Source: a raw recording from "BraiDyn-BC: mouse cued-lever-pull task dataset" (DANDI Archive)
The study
25 water-restricted, head-fixed mice were trained over 15 sessions to pull a lever with the right forelimb within 1 s of a tone and hold it for water. The collection was made to relate cortex-wide activity to movement and to behavioural change during learning.

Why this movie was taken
It is one of many recordings, not chosen for what it shows. Male VGluT1-Cre::Ai162 mouse VG1-GC#116, awake, training day 12. GCaMP6s in excitatory neurons reports population calcium, imaged through the intact skull. Left panel: blue-excited fluorescence, fixed contrast. Right panel: blue minus violet dF/F (brighter = more active; some blood-flow signal remains on vessels), against each pixel's 25th percentile in the clip, -3.2% to +20.8%. Olfactory bulbs at top, visual cortex at bottom, left hemisphere on the left. 199 frames, 0-59.4 s, about 0.3 s apart, each averaging 9 raw frames, so faster events are blurred. Scale not recorded. Tones (0.2 s) at 3.8 and 53.4 s, each followed by too short a pull and no water. Licks 4.0-4.7 and 53.7-54.4 s. Pulling bouts include 4.0-5.9, 8.9-9.6, 20.8-21.7, 28.5-29.2, 39.8-40.5, 49.3-49.9 and 53.7-56.5 s, with other short ones. The load sensor also recorded body movement.

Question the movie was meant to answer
Does activity across the dorsal cortex change around tones, lever pulls, licks and other movement, and if so where and when?

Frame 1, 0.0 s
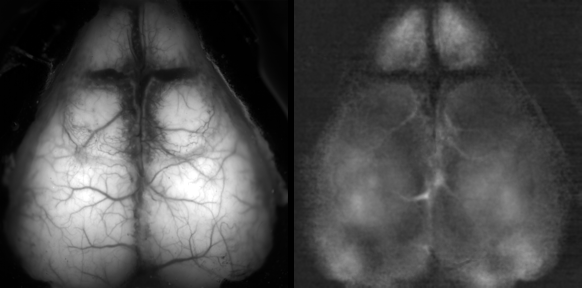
Excitatory neurons across the dorsal cortex of this awake, head-fixed mouse carry GCaMP6s, which brightens when spiking and synaptic input raise their calcium. Each patch therefore reports the pooled activity of many cells and their processes, probably weighted toward the upper layers. Frontal motor areas help plan and drive the forelimb and tongue, the somatosensory areas behind and lateral to them receive touch and limb feedback, and visual cortex lies at the back. Callosal fibres and shared thalamic and neuromodulatory input tend to couple the two hemispheres. The recording asks how this network changes around tone, pull and lick in a mouse with twelve days of training.

Before the first tone, the cortex is already raised and uneven. A short uncued pull starts at 0.2 s, so this frame may include its onset. The olfactory bulbs are about as active as the somatosensory areas, perhaps reflecting sniffing, which is not measured here. Broad, roughly mirror-image patches in presumed somatosensory cortex and in posterolateral, probably visual, cortex stand above their low-activity reference, while frontal motor cortex stays dim. This symmetry fits body-wide movement or a shared internal state better than a command to the right forelimb alone, which should favour the left hemisphere. The sharp bright branches at the midline follow large veins, so they probably report a blood change rather than neuronal firing.

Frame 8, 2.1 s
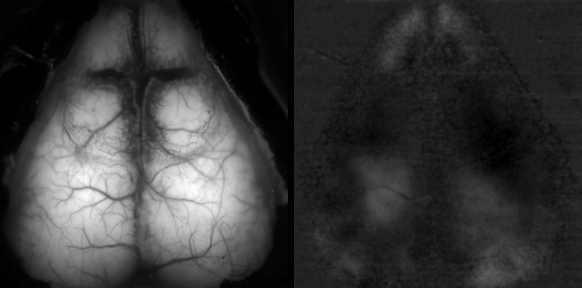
Excitatory neurons in both hemispheres fire together in a strong burst around a short uncued pull (0.2-0.7 s) and then quieten, all before the first tone. Calcium climbs in the left and right presumed somatosensory cortex to about 12-13% above reference at 0.6-0.9 s, while frontal motor cortex rises only to about 5%. The olfactory bulbs peak at 0.6-1.2 s and then fade too. Limb and body feedback from the pull probably contribute. Because the two sides respond almost equally, shared thalamic, callosal or arousal-related drive must add to any right-forelimb signal.

The decline is uneven: the lateral and anterior parts fall first, leaving a medial patch in each hemisphere, stronger on the left. By 2.1 s an anterolateral region, deepest on the right, lies below its low-activity reference. Falling spiking followed by slow GCaMP6s decay probably explains much of this. A delayed blood-volume rise could deepen the dip, since midline vessels lose their brightness and a left-hemisphere vessel turns dark.

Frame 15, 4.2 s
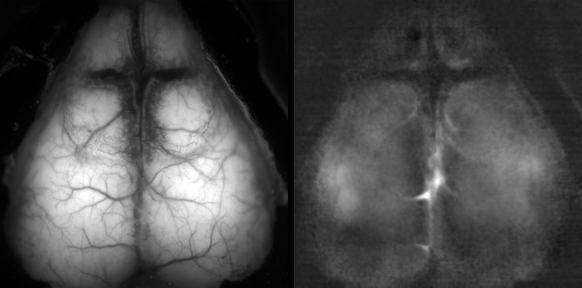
Excitatory neurons in both hemispheres move from quiet into broad activation as the mouse hears the tone, pulls and licks, though part of this activity precedes the tone. Posterior, probably visual, cortex stays about 4-5% above reference for roughly a second (2.4-3.3 s). A lateral patch, probably whisker somatosensory cortex, appears on the left by 3.0 s and strengthens by 3.6 s with a weaker right counterpart. The load sensor shows little body movement at 2-4 s, so whisking or anticipation is likelier than a body movement. The olfactory bulbs meanwhile fall below reference, then partly recover.

At 3.9-4.2 s calcium rises across frontal motor and somatosensory cortex, while posterior cortex rises less. Tone, pull and licking are too close together to separate here. The bilateral pattern fits licking, posture and arousal added to the right-forelimb command, with no clear left dominance.

Midline veins flare within about 0.3 s, just as the pull starts. In other mice the large draining veins lose haemoglobin at the onset of running (PMC11931294). Brief emptying that lets more light through is therefore likely, with depth movement or pressure change also possible.

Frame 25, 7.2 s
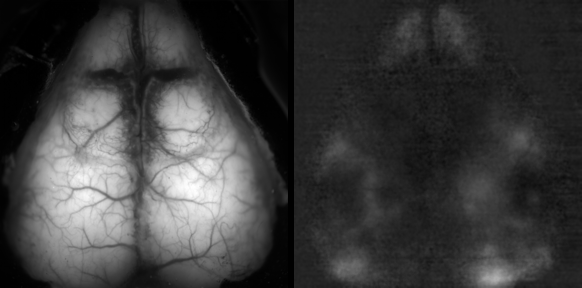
Excitatory neurons finish their movement-related burst and shut down in sequence from front to back. At 4.8 s calcium is high in both hemispheres across lateral frontal and somatosensory cortex, with lateral hot spots, probably face or mouth areas engaged by licking (4.0-4.7 s). A distinct left frontal patch, without an equally compact right partner at 4.8-5.1 s, is the first hint of the command or feedback expected for the right forelimb.

Frontal calcium is fading by 5.7 s, before the pulling bout ends at 5.9 s, and is near or below reference by 6.3 s. Somatosensory activity lasts longer, perhaps through continuing limb and body feedback, then hollows out around a quiet lateral core, probably whisker cortex. Posterior, probably visual, patches persist to 7.2 s, led by a right medial one that climbs to about 12% while the rest of the cortex fades. The olfactory bulbs recover, peak at 5.4-6.0 s and decline, perhaps with sniffing.

The midline flare is mostly gone by 4.8 s, favouring a brief change in the veins at movement onset over the slow blood-volume rise that follows neuronal activity.

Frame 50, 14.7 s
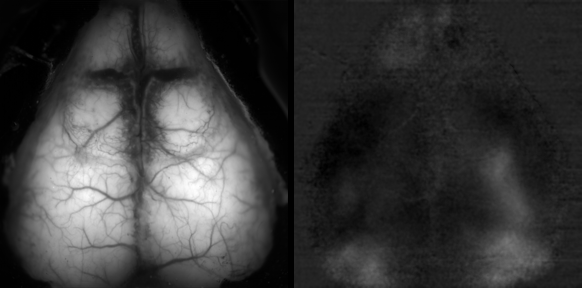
Excitatory neurons go through two more bilateral activations without a tone or recorded licking. Each comes with an uncued pull and is followed by quiet in the front and middle of the cortex. At 9.6 s, as the first pull ends (8.9-9.6 s), calcium is high in both somatosensory cortices and strongest in the olfactory bulbs, but frontal motor cortex rises only weakly. The stronger frontal response around the first tone may therefore have depended on the cue, licking or a longer pull. Left dominance is again absent, so body-wide movement or arousal probably outweighs the right-forelimb signal. Midline veins flare at 8.7 s, again at pull onset.

By 10.8 s somatosensory calcium has collapsed, while posterior, probably visual, cortex brightens, especially on the right; the bulbs fade later, lying below reference from about 11.7 s. A weaker repeat with a shorter pull (12.8-13.2 s) again pairs bulbs with somatosensory cortex by 13.5 s. Rodents often coordinate sniffing with whisking (PMC4887653), a plausible but unmeasured link. At 14.7 s the left anterolateral cortex is below reference, while a right parietal strip and both posterior patches remain active, repeating the late posterior persistence seen after the first trial.

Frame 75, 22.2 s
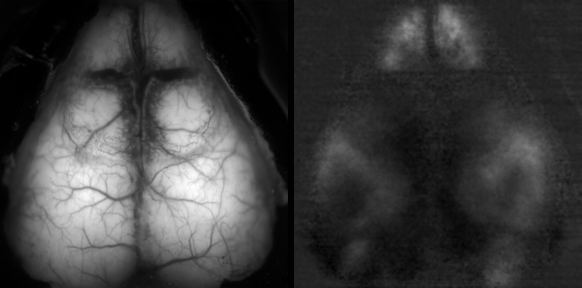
Excitatory neurons shift between two network patterns, one following pulls and one in the gap between them. At 15.9 s, just after a short uncued pull (15.1-15.6 s), the olfactory bulbs and both somatosensory cortices are active together, with calcium forming a partial ring around a quieter lateral core; by 17.1 s nearly everything has faded. A smaller repeat follows the brief pull at 17.4-17.6 s.

Activity then moves forward. Anterolateral cortex, perhaps face or mouth areas, brightens at 18.6 s, mostly on the left, while regions behind it lie below reference. Paired frontal motor patches follow, slightly stronger on the left, as the bulbs fall below reference. They hold about 3-4% to 19.8 s but have faded to about 2% before the next pull starts at 20.8 s. Preparation is possible, but this is not a rise building into the pull. The load sensor is nearly still at 18-20 s, so a large unlisted movement is unlikely. Frontal cortex can thus activate without tone or licking, though at about half the level of the first trial.

Paired lateral patches, probably whisker cortex, build from 20.1 s, as before the first tone. During the pull (20.8-21.7 s) calcium is high in both lateral somatosensory cortices, probably from limb and body feedback, and the midline veins flare again at its onset. By 22.2 s the bulb-and-ring pattern returns, perhaps as sniffing and whisking resume.

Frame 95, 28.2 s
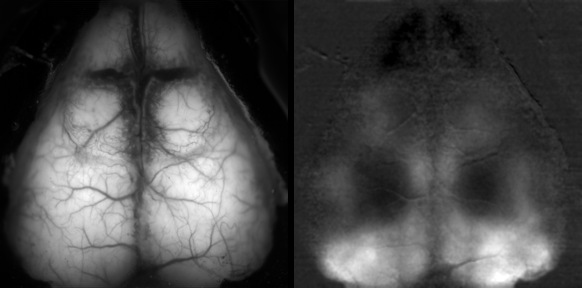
Excitatory neurons alternate again between two network patterns, ending in the strongest visual-area activation so far. As the bulb-and-ring pattern collapses by 23.1 s, the olfactory bulbs and medial parts of both somatosensory cortices fall below reference, leaving small posterior patches. Bulbs and somatosensory cortex recover together during a short uncued pull (24.7-25.2 s), consistent with limb and body feedback plus sniffing. Calcium then spreads toward the midline and back at 26.1 s, and by 27.3 s survives mainly in a faint medial posterior wedge, probably retrosplenial cortex.

Between 27.3 and 28.2 s, both presumed visual cortices brighten to about 15%, with medial strips and weaker frontal patches, while the bulbs and paired parietal-somatosensory cores drop. This just precedes the pull listed at 28.5 s. Arousal is a good candidate: in other mice the onset of running depolarizes primary visual cortex while whisker cortex hyperpolarizes (PMC5883328). Eye movement or visual input could also drive it. The brain is almost still in the motion-corrected images, so displacement cannot readily explain such broad brightening. Posterior activity therefore does not only follow movement, as earlier episodes suggested.

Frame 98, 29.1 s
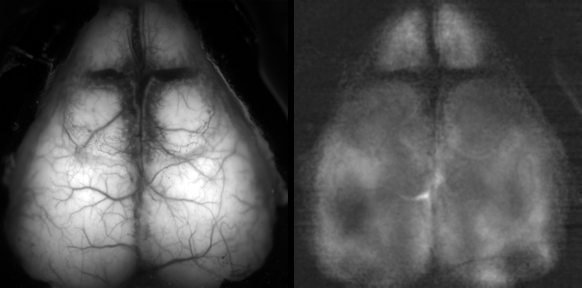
Excitatory neurons switch during the uncued pull (28.5-29.2 s) from the posterior-dominated pattern to the bulb-and-somatosensory one. The left visual area fades first, by 28.5 s, while the right stays strong. By 28.8 s both have dropped sharply, leaving small right posterior patches. The olfactory bulbs rise from below reference to strongly active, and the quiet parietal-somatosensory cores fill in. Faster sniffing, whisking and body feedback could drive this exchange, but only the pull and load are measured.

By 29.1 s left anterolateral somatosensory cortex strengthens in front of a quiet lateral core. It exceeds its right counterpart, so right-forelimb feedback is possible, but face input is equally plausible. Frontal motor cortex stays modest and nearly symmetric.

Midline veins flare within 0.3 s of pull onset, as at most earlier pulls. The right visual signal halves in about 0.3 s. That is quick but within the range reported for GCaMP6s in mouse visual cortex (half-decay 0.36 ± 0.30 s in one line, PMC4177405), so excitation probably stopped abruptly as the movement began.

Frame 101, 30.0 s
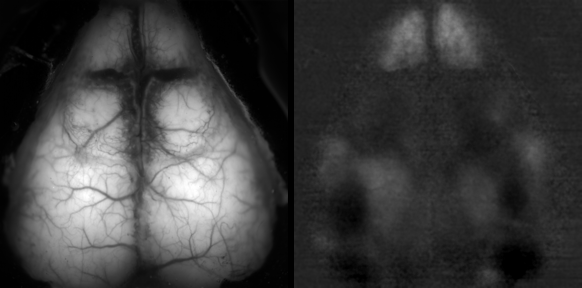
Excitatory neurons shut down across most of the cortex as the uncued pull ends (29.2 s), while the olfactory bulbs stay active. Left anterolateral somatosensory cortex peaks near 29.4 s, again ahead of the right, then fades. Frontal motor and midline cortex are near reference by 29.7 s, so the movement-related activation outlasts the pull only briefly. By 30.0 s weak calcium survives in paired anterolateral and medial parietal patches, probably face or limb and trunk areas.

Between these patches, the lateral cores sink below reference on both sides, as do posterolateral visual areas, most deeply on the right. Withdrawn excitation or local inhibition could explain this. The right visual area was among the brightest at 28.2 s, so a delayed, incompletely corrected blood-volume rise is also plausible there.

If the cores are whisker cortex, their silence beside active bulbs weakens my repeated link between bulb activity and coordinated sniffing and whisking.

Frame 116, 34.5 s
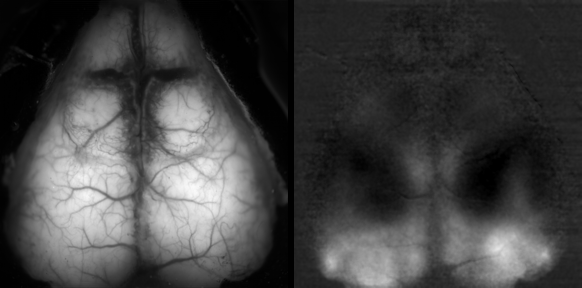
Excitatory neurons move from post-pull quiet through one brief bilateral activation into a second strong visual-area activation. At 30.6 s the olfactory bulbs fade and both visual areas lie below reference. By 31.5 s the bulbs are below reference too, while medial frontal cortex, slightly more on the left, a paired midline wedge (probably retrosplenial) and the lateral visual margins rise weakly. Somatosensory cortex joins at 32.4 s, as the mouse makes a very brief pull (32.3 s), the bulbs peak near 33.0 s, and most of this collapses by 33.6 s. Even a very short pull thus brings the bulb-and-somatosensory pattern.

At 34.2-34.5 s both visual cortices and medial strips are bright, reaching about 11%, while the parietal-somatosensory cores drop and the bulbs stay dim. As at 28.2 s, a pull is listed soon after, here at 35.1 s. Recurrence of the same pattern without measurable brain displacement favours a real network state, perhaps linked to arousal or eye movement.

Right visual cortex stays partly dark until about 33.6 s, long after the left begins recovering. The violet-excited reference there has already recovered by 31.5 s, so blood volume explains the late part poorly and lasting suppression of the side that had stayed bright longer is plausible.

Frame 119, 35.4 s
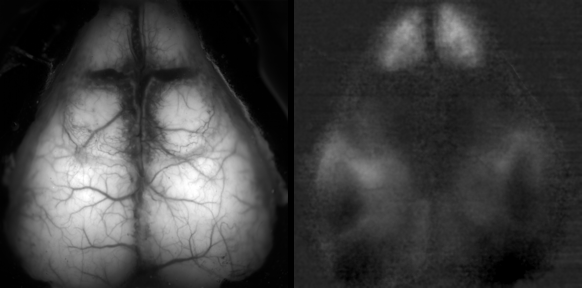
Excitatory neurons repeat the exchange seen after 28.2 s, moving from the visual-dominated pattern to the bulb-and-somatosensory one, again around an uncued pull (listed at 35.1 s). The order is clear: both visual cortices lose much of their signal by 34.8 s as the parietal-somatosensory cores begin to recover, and the olfactory bulbs rise only from 35.1 s, becoming the most active region by 35.4 s. The visual fall thus starts just before the lever moves, whereas the bulb rise comes with it. Anterolateral somatosensory arcs form together with the bulbs, stronger on the left. Because a left bias accompanies this pull and the one at 28.5 s, right-forelimb feedback is possible, although the pull at 8.9 s lacked it; face input or a standing asymmetry could also contribute.

The lateral cores and posterolateral visual areas finish below reference, deepest on the right. Suppressed firing or a delayed blood-volume rise could contribute.

The visual signal falls to about a quarter within 0.3 s, faster than GCaMP6s usually decays. A midline-draining vessel flips from dark to bright, but the raw calcium-sensitive fluorescence falls just as steeply, so the loss does not come from the blood correction.

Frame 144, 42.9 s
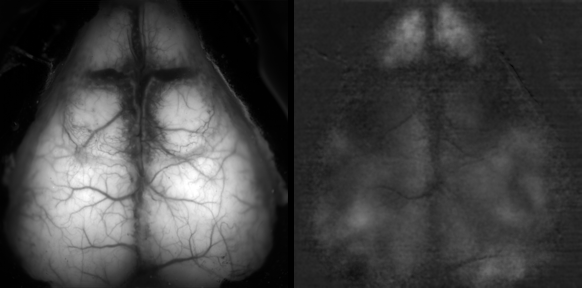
Excitatory neurons first fall into the deepest shared quiet so far, then reactivate around three uncued pulls. At 36.6 s both parietal-somatosensory cores and both visual areas are far below reference, and the olfactory bulbs are weak. Withdrawn excitation is plausible, with blood volume possibly deepening the dip. A very short pull (36.7-36.9 s) lifts the bulbs to about 6% but the cortex only weakly. By 37.8 s the bulbs are still active while somatosensory cortex is low, so the two can uncouple.

At 39.0 s paired frontal motor patches rise weakly as the bulbs drop below reference, about 0.8 s before the next pull, and fade before it. A paired midline wedge, probably retrosplenial cortex, brightens at 39.6 s. Midline veins flare at 39.9 s as the pull starts (39.8-40.5 s), and by 40.5 s, with the flare gone, both somatosensory cortices and the bulbs are active, favouring a neuronal source.

A focal right posterolateral patch appears at 41.4 s, and with the third pull (41.7-42.0 s) calcium spreads to medial frontal, midline and lateral somatosensory cortex, highest laterally on the right. By 42.9 s the focus has passed to the matching left site, perhaps barrel or higher visual cortex, so the hemispheres can also act separately.

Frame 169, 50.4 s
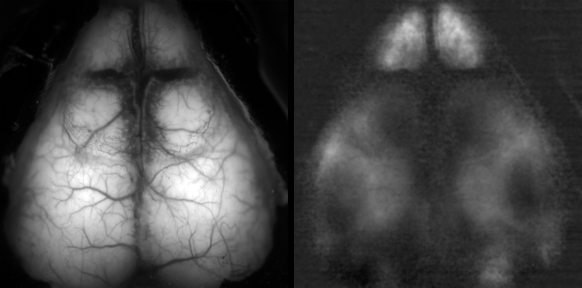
Excitatory neurons pass from weak, shifting activity into a strong, mostly left-sided visual activation just before an uncued pull (49.3-49.9 s), then return to the bulb-and-somatosensory pattern. Short pulls at 44.0 and 46.1 s are each followed by modest somatosensory activity on both sides. By 46.8 s calcium still fills lateral somatosensory cortex while the bulbs are only weakly active and visual areas lie below reference.

At 48.0 s somatosensory cortex and bulbs drop below reference as posterolateral patches and faint frontal ones rise. Left visual cortex then climbs to about 16% at 48.6 s, against about 5% on the right, with the bulbs and parietal-somatosensory cores dark. This is the third strong visual activation that comes within a second before a listed pull (after 28.2 and 34.5 s), but the first dominated by one hemisphere. It decays by 49.2 s. Frontal cortex rises only about 1-2% before this pull, so the movie gives little support to frontal preparation here.

Midline veins flare at 49.5 s, and by 50.1-50.4 s the bulbs, both anterolateral somatosensory areas and frontal cortex are active around quiet lateral cores. If the cores are whisker cortex, this further separates bulb activity from whisking. Anterolateral cortex is again slightly stronger on the left, and a small right visual patch begins to rise.

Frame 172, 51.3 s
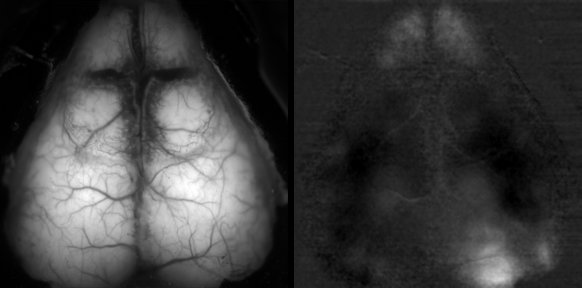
Excitatory neurons in right visual cortex become the most active population while the post-pull bulb-and-somatosensory pattern shuts down. The right posterior patch strengthens and widens steadily from 50.4 to 51.3 s, alongside a smaller, separate lateral patch and with no matching rise on the left. This reverses the side that led at 48.6 s, so the two visual cortices are active in turn rather than together. The pair of patches could be primary visual cortex and a connected higher visual area responding to input from the left visual field. Visual input and eye movements were not reported, so one-sided spontaneous activity is equally possible. In other mice, the monocular part of visual cortex is also less tied to its opposite partner than most areas (PMC6510533).

Anterior and lateral somatosensory cortex falls first. A left anterolateral focus lingers until 51.0 s, then both sides sink below reference, more extensively on the right. Medial parietal patches and the olfactory bulbs fade more gradually, probably combining reduced firing with GCaMP6s decay.

The right patch spreads well beyond its large vessel while the violet-excited reference stays flat, so blood signal contributes little to it.

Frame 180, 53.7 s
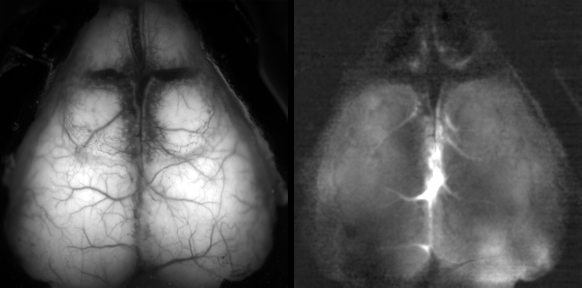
Excitatory neurons shift into a forward, cue-independent state before the second tone, then activate broadly as the mouse pulls and licks. Right visual cortex stays active as the remaining bulb activity fades. By 52.5 s, paired frontal-anterolateral patches and a weak left posterior partner appear, and the bulbs drop below reference by 52.8 s. This precedes the tone (53.4 s), so it cannot be a response to it. The frontal patches reach about 3% and then ease before the pull.

At 53.4 s right visual activity surges from about 6% to 17% and extends forward along a lateral strip. Tone-evoked input is possible, but the surge builds on ongoing one-sided activity, and this frame may barely include the tone. It also fits the visual surges that came just before the pulls at 28.5, 35.1 and 49.3 s without any tone.

By 53.7 s calcium is raised across both frontal and lateral somatosensory cortices, again without clear left dominance, so tone, pull and licking remain inseparable. Midline veins flare abruptly as at the first trial. The flare is a blood signal at movement onset, and it is confined largely to the veins, so most of the cortical rise is probably calcium.

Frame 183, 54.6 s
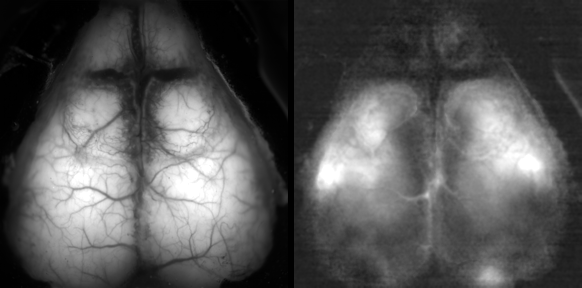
Excitatory neurons build a strong, bilateral frontal and somatosensory activation while the mouse licks (53.7-54.4 s) and keeps pulling. Calcium climbs in every frame, with lateral foci emerging by 54.0 s and becoming the most active sites by 54.6 s. They lie in probable face or mouth cortex, and their return with licking, as in the first trial, supports orofacial drive. Their growth just past the last lick fits slow GCaMP6s accumulation or continued mouth movement.

A compact left frontal patch also returns, beside a broader right-sided rise. It could include right-forelimb command or feedback, but a standing left bias remains possible. Medial strips stay quiet, so the activation is regional rather than cortex-wide.

Right visual activity shrinks to a small posterior patch as the lateral one disappears, and the olfactory bulbs recover slightly.

The midline flare holds to 54.3 s and drops by 54.6 s as cortical calcium keeps rising, so the cortical activation does not depend on the vein signal.

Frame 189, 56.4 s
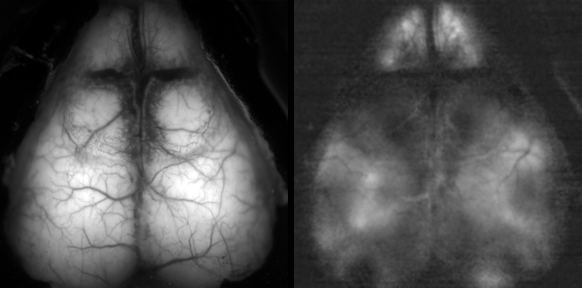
Excitatory neurons reach the peak of this trial's activation and then shut down from the front while the mouse is still pulling. Calcium is highest at 54.9 s in lateral frontal and probable face or mouth cortex (about 17-20%), about 0.5 s after the last lick, then falls quickly. Frontal motor cortex is down to about 3% on the left and 6% on the right by 56.1 s, before the pulling bout ends (56.5 s). As in the first trial, strong frontal activity marks the early action more than the sustained pull; the end of licking and slow GCaMP6s decay probably shape this course.

The olfactory bulbs surge between 54.9 and 55.2 s, overlapping the frontal decline, and by 56.1 s are among the most active regions together with somatosensory cortex. The ring around quiet lateral cores returns, with a left parietal focus emerging by 55.8 s, perhaps limb or trunk cortex receiving feedback. Dark vessel branches on the right suggest some residual blood signal.

The hemispheres are nearly equal at the peak, and the right anterolateral cortex then stays higher (about 15% against 12% at 55.8 s). The left bias seen after several pulls is therefore not constant, and a dominant right-forelimb signal is less likely.

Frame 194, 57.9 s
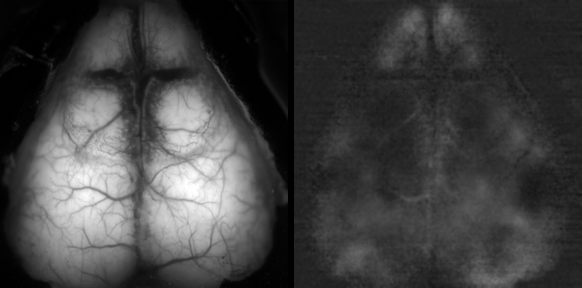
Excitatory neurons complete the second trial's shutdown from front to back after the pull ends (56.5 s), repeating the sequence of the first trial. The bulb-and-ring pattern holds until 56.7 s, about 0.2 s past the pull. Anterolateral and medial somatosensory cortex then fades, while paired foci at the border of presumed somatosensory and visual cortex stand out at 57.0 s and dim by 57.6 s. Withdrawn feedback and arousal, drawn out by GCaMP6s decay, would fit this graded loss.

The right partner makes a one-sided right-forelimb source for the left parietal focus less likely. Its position also allows posterior parietal or higher visual cortex, so my limb-or-trunk label at 56.4 s was too narrow.

By 57.9 s weak calcium remains mainly in visual areas, broader on the right, with a left patch newly visible. The right lateral core sinks below reference, through reduced firing or uncorrected blood volume. The olfactory bulbs fall sharply between 57.3 and 57.6 s and stay only weakly active, perhaps as sniffing subsides.

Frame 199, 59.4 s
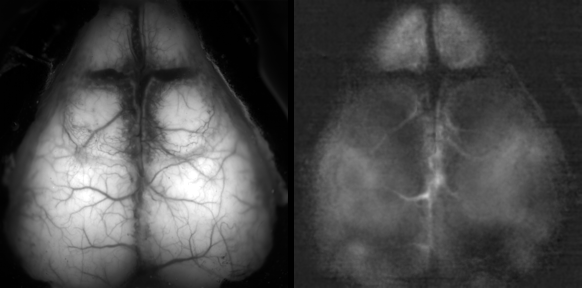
Excitatory neurons settle into quiet except for paired visual-area foci, then begin another bilateral activation as an uncued pull starts (59.2-59.4 s), with no tone or lick. As the olfactory bulbs fade, the broad right visual activity contracts to a lateral focus. The left focus strengthens until the two nearly mirror each other at 58.5-58.8 s, probably in lateral visual cortex coupled through callosal or shared thalamic input. Medial right visual cortex falls to or below reference and stays there, through reduced firing or uncorrected blood volume.

At 59.1 s the midline veins flare at pull onset while lateral somatosensory calcium rises only slightly. By 59.4 s both somatosensory cortices and the bulbs are clearly active, the lateral cores fill in and the visual foci fade. The flare is nearly unchanged as calcium climbs, so the vein signal leads the neuronal one; sensory feedback and arousal from the pull are likely drivers, with sniffing possible. Frontal motor cortex rises less, and left dominance is absent. The clip thus ends with one more bilateral activation that accompanies a pull and needs no cue.

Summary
Excitatory neurons in the dorsal cortex and olfactory bulbs form coupled networks that, in this awake mouse, switched between activity patterns every second or so, largely in step with its pulls. The most frequent pattern paired the bulbs with both somatosensory cortices, often as a ring around quieter lateral cores (9.6, 22.2, 29.1, 35.4, 59.4 s), and it came during or just after pulls. Visual areas were brightest while the somatosensory cores and bulbs were low (28.2, 34.5, 48.6 s, the last mostly on the left). Weaker paired frontal patches rose while the bulbs dimmed (19.8, 39.0, 52.5 s). A deep shared quiet came at 36.6 s.

Around both cued trials, frontal and probable face or mouth cortex joined somatosensory cortex (3.9-4.8 and 53.7-54.9 s). The front then shut down first, fading before pulling ended, and posterior areas faded last. Shared thalamic, callosal and arousal-related drive, sensory feedback and licking could shape these patterns, with declines slowed by GCaMP6s decay. Midline veins flared at the onset of most pulls, probably as they briefly lost blood, and blood volume probably deepened some dark regions.

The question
The movie answers this partly, most clearly for pulls. Somatosensory calcium on both sides is low before a pull, rises from its onset and averages highest about 0.6 s later; every large somatosensory peak here falls within 1.5 s after a pull began. The same rise follows pulls in two earlier sessions of this mouse. The bulbs rise with it. Frontal cortex responds strongly only in the two cued trials (7-8% and 17-18%, against about 2-6% at other pulls), fading by 6.3 and 57.3 s. Tone, pull and licking nearly coincide in those trials, so their effects cannot be separated, and some activity precedes each tone (3.0-3.6, 52.5 s). The left side shows little sign of the right forelimb: left anterolateral somatosensory cortex exceeds the right by about half a percentage point on average after pulls, but not at every pull.

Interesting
1. Visual areas surged within a second before four pulls (28.2, 34.5, 48.6, 53.4 s) and gave way to bulb or somatosensory activity as the animal moved. Similar surges precede some pulls in an earlier session, but others here had no prompt pull (10.5, 51.9 s). In other mice, arousal first excites and then inhibits primary visual cortex while whisker cortex is inhibited (PMC5883328), which would fit. I am confident of the pattern and unsure of its cause. Pupil, eye and whisker recordings, with a calcium-insensitive fluorophore control, would test it.

2. The olfactory bulbs dimmed in the half second before pulls and brightened to about 5% in the second after onset. Breathing may pause or slow before action and quicken with it. Frontal cortex, by contrast, was on average no higher before pulls than at other times, so the frontal patches are weak evidence of preparation. Confidence is moderate for the bulbs, whose dip is weaker in two other sessions. Breathing recordings aligned to pulls would test it.

3. The two visual cortices activated in turn: left at 48.3-48.9 s, then right from 50.4 to 53.4 s, before paired lateral foci appeared (58.5-58.8 s). Left and right signals were far less correlated in visual cortex (about 0.5) than in somatosensory or frontal cortex (about 0.96). Visual input, eye movement or weak callosal coupling of the monocular visual field (PMC6510533) could explain this. Confidence is high in the asymmetry and low in its cause. Eye tracking, darkness and callosal silencing would help.

